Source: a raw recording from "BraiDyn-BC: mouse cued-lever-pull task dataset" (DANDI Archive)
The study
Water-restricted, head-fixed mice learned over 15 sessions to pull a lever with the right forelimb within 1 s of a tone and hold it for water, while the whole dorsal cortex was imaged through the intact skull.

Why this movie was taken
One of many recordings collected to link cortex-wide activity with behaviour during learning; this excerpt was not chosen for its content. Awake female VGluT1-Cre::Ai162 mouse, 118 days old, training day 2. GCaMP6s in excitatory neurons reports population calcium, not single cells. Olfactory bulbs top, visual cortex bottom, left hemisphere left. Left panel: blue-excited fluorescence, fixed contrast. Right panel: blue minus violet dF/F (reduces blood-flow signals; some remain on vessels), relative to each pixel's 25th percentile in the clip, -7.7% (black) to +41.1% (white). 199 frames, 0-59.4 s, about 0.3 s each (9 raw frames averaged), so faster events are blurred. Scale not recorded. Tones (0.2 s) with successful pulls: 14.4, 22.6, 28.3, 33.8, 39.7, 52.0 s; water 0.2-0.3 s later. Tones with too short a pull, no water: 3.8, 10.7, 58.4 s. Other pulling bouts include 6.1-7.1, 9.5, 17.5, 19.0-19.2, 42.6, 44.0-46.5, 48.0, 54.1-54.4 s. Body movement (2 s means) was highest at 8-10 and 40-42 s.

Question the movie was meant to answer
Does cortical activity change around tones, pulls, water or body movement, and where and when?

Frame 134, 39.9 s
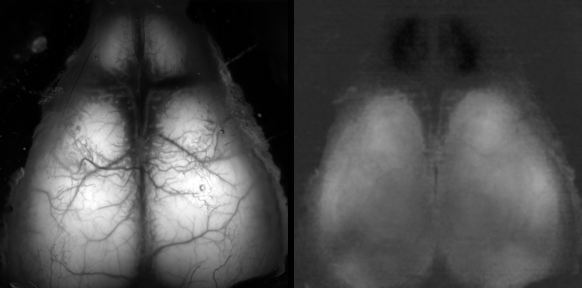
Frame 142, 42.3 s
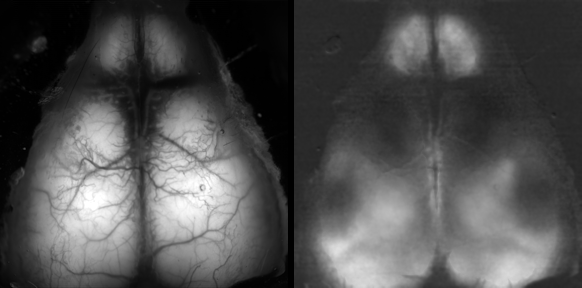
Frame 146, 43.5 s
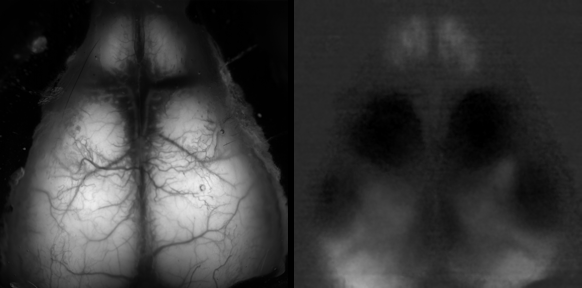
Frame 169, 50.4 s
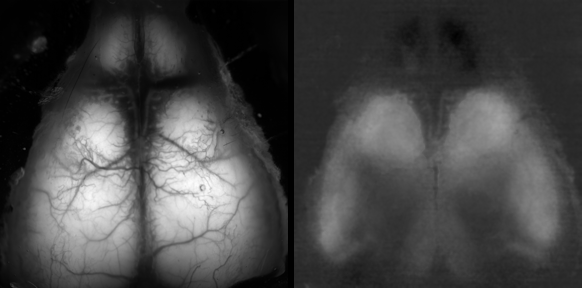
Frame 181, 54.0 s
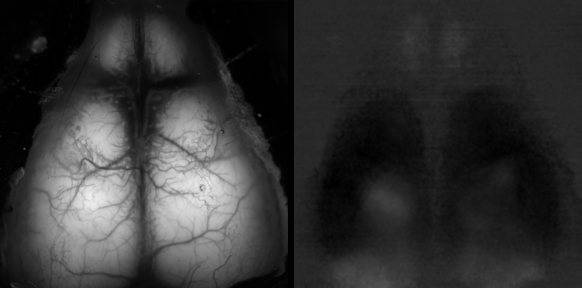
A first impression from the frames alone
Olfactory bulbs fall below baseline while frontal-lateral cortex is active, then rise after each tone. Seen: the bulbs are darker than their surroundings at 39.0, 50.4-50.7 and 55.8-57.6 s, when frontal and lateral cortex are bright. At 39.9 s they stay low even though almost all dorsal cortex is active. They then recover to positive values after the tones (42.3, 52.5, 58.8-59.4 s), with or without water. They also stay bright after cortex collapses at 30.9 and 35.7 s. The bulbs therefore follow a partly independent drive that opposes the frontal-lateral state. Established: sniffing can raise mitral and tufted calcium without added odour (PMC3610170). Inference: breathing slows or becomes shallow in the still, ready state and sniffing resumes with task engagement. Centrifugal inhibition of the bulb is a less obvious alternative.

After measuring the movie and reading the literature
Smell bulbs brighten after pulling, fade when still
In four awake mice given no deliberate smell, the olfactory bulbs usually brightened about a second after the animal began to pull a lever (45 of 52 separate pulls, most without a tone) and were dimmer when it kept still; the cause, perhaps sniffing, was not measured.

Breathing was not recorded in this movie, so the cause stays inferred, and in the main clip the isolated uncued pulls went against my reading (0 of 2).

The first reader's description holds. Both olfactory bulbs fall to about -4 to -5% at 39.0, 50.7 and 57.6 s, while frontal cortex is at +12 to +17%. They rise after 8 of 9 tones, and stay positive when frontal cortex collapses at 30.9 and 35.7 s. The two bulbs agree (r=0.98), blue light alone shows the same trace (r=0.994), and brain shifts explain about 5% of the change. But sub-baseline values are almost confined to the last 22 s, and 'baseline' is a percentile of this clip. At 22 and 27 s frontal cortex is strongly active with bulbs at or slightly above baseline.

Across six movies of four mice, the bulb rises after 45 of 52 isolated pull onsets, against 24.8 expected from shifted times. Uncued pulls do so in 29 of 35 cases. Most onsets (34 of 37 that could be matched) rise more than pull-free moments with a similar starting level, so this is not simply rebound. Body movement correlates with the bulb in all six movies (r=0.34-0.62), and the bulb follows posterior-medial cortex by 0.3-0.6 s. In the main clip alone, tone and movement cannot be separated: 7 of 7 cued pulls rise.

Frontal 'opposition' is largely timing: frontal activity is present in the wait and at onset, while the bulb rises last and then fades. In the main movie's quiet frames the correlation is -0.32, and 0.00 once time since the last pull is removed. Elsewhere the sign is mixed: negative in three movies, positive in two. Still-bin correlations are negative in all six, so active opposition remains possible but weakly supported.

Sniffing accompanying movement is a plausible cause: PMC3610170 shows bulb-wide calcium changing with sniff bursts without odour. Single-cell work reports mixed directions, and arousal signals or cortical feedback axons are alternatives.

The nearest paper is the dataset's own. It reports, for one session, that pull-aligned bulb activity matches pupil dilation together with retrosplenial, auditory and visual areas. What I did not find in print is the low bulb in the wait and these counts. This is a real, repeatable pattern in these clips, but a new case of a known kind.

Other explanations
1) Active opposition of frontal state and bulb (e.g. centrifugal inhibition while waiting). For: zero-lag r=-0.34 (p=0.041) main, -0.35 (p=0.01) 16130692, -0.22 (p=0.021) 16130902; still-bin r negative in 6 of 6 (7-14 bins each); bulb significantly low at frontal peaks in 16130685, 16130692, 16130720 and the resting movie (p 0.000-0.042). Against: main partial is 0.00 after time since pull and signs are mixed; many frontal peaks near pulls fall just before the lagging bulb rise; at rest the bulb average is flat around 21 peaks. About 12%.
2) Arousal neuromodulation or cortical feedback axons instead of airflow. The source paper matches bulb and pupil time courses. Cannot be separated here. About 25% as main cause; may coexist with sniffing.
3) Direct tone or reward response. For: tone shift p=0.016 (main), 0.005 (16130876); main uncued pulls fail (0 of 2). Against: 29 of 35 uncued pulls rise across movies. About 5% as the general cause; more is possible for the main clip alone.
4) Blood flow, motion or display. Implied violet bulb change in main is about +/-2% against a range of about 30%; blue-only steps agree (46 of 52 positive). In some other mice blue-only exceeds corrected, so blood flow contributes there (a check plot). Under 5%. No GFP control.
5) Odour of water or spout. Not excluded, but uncued pulls without water give rises. Under 5%.

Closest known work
NEAREST: PMC12307678 (opened): same dataset; reports bulb with posterior sensory areas and pupil after the pull. Left over here: the low bulb in the wait before pulls, the lag behind cortex, and the uncued-pull counts.
PMC3610170 (opened): wide-field GCaMP2 of mitral/tufted cells, awake head-fixed mice; bulb-wide signal follows sniffing, and fast sniff bursts alone change it without odour. No lever task, no cortex.
PMC6306510 (passages): whole-cell; 51% of mitral/tufted cells track inhalation duration without odour, direction differing by putative type. So a population rise with sniffing is not guaranteed.
PMC7378796 (passages): baseline sniff-locking; cites tufted depolarising and mitral hyperpolarising with faster sniffs.
PMC8007577 (passages): rat respiration changes with state; LFP, not calcium.
PMC7179949 (passages): wide-field bulb signals among the best decoders of paw position; authors suggest nose movement. No wait-period low.
PMC10936853 (abstract only): reward-related mitral inhibition, evoked by odours.

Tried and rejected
Haemodynamic origin in main (r=0.994 blue-only vs corrected). Motion (5% of the rise-to-dip pattern), although small residual shifts still correlate with the bulb (r=0.62). Regression from a low level (34 of 37 matched onsets still rise more), with few pull-free control frames (15-43) in task movies. Tone as the general cause (29 of 35 uncued pulls), which fails in the main clip (0 of 2). Frontal opposition independent of elapsed time: not supported in main, mixed elsewhere.
PROCESSING: nine raw frames averaged to 0.3 s cannot make a 1-2 s lag but hide sniff-by-sniff signals; GCaMP6s decay was not deconvolved and may stretch the lag and the fade. The percentile baseline decides what counts as 'below', and the one-minute excerpt limits dips to a few waits. Blue minus violet does not create the rises, as blue-only shows them. Box positions were hand-placed. Tests needed but not possible here: breathing or pupil regression, naris occlusion, GFP mice, whole-session alignment.

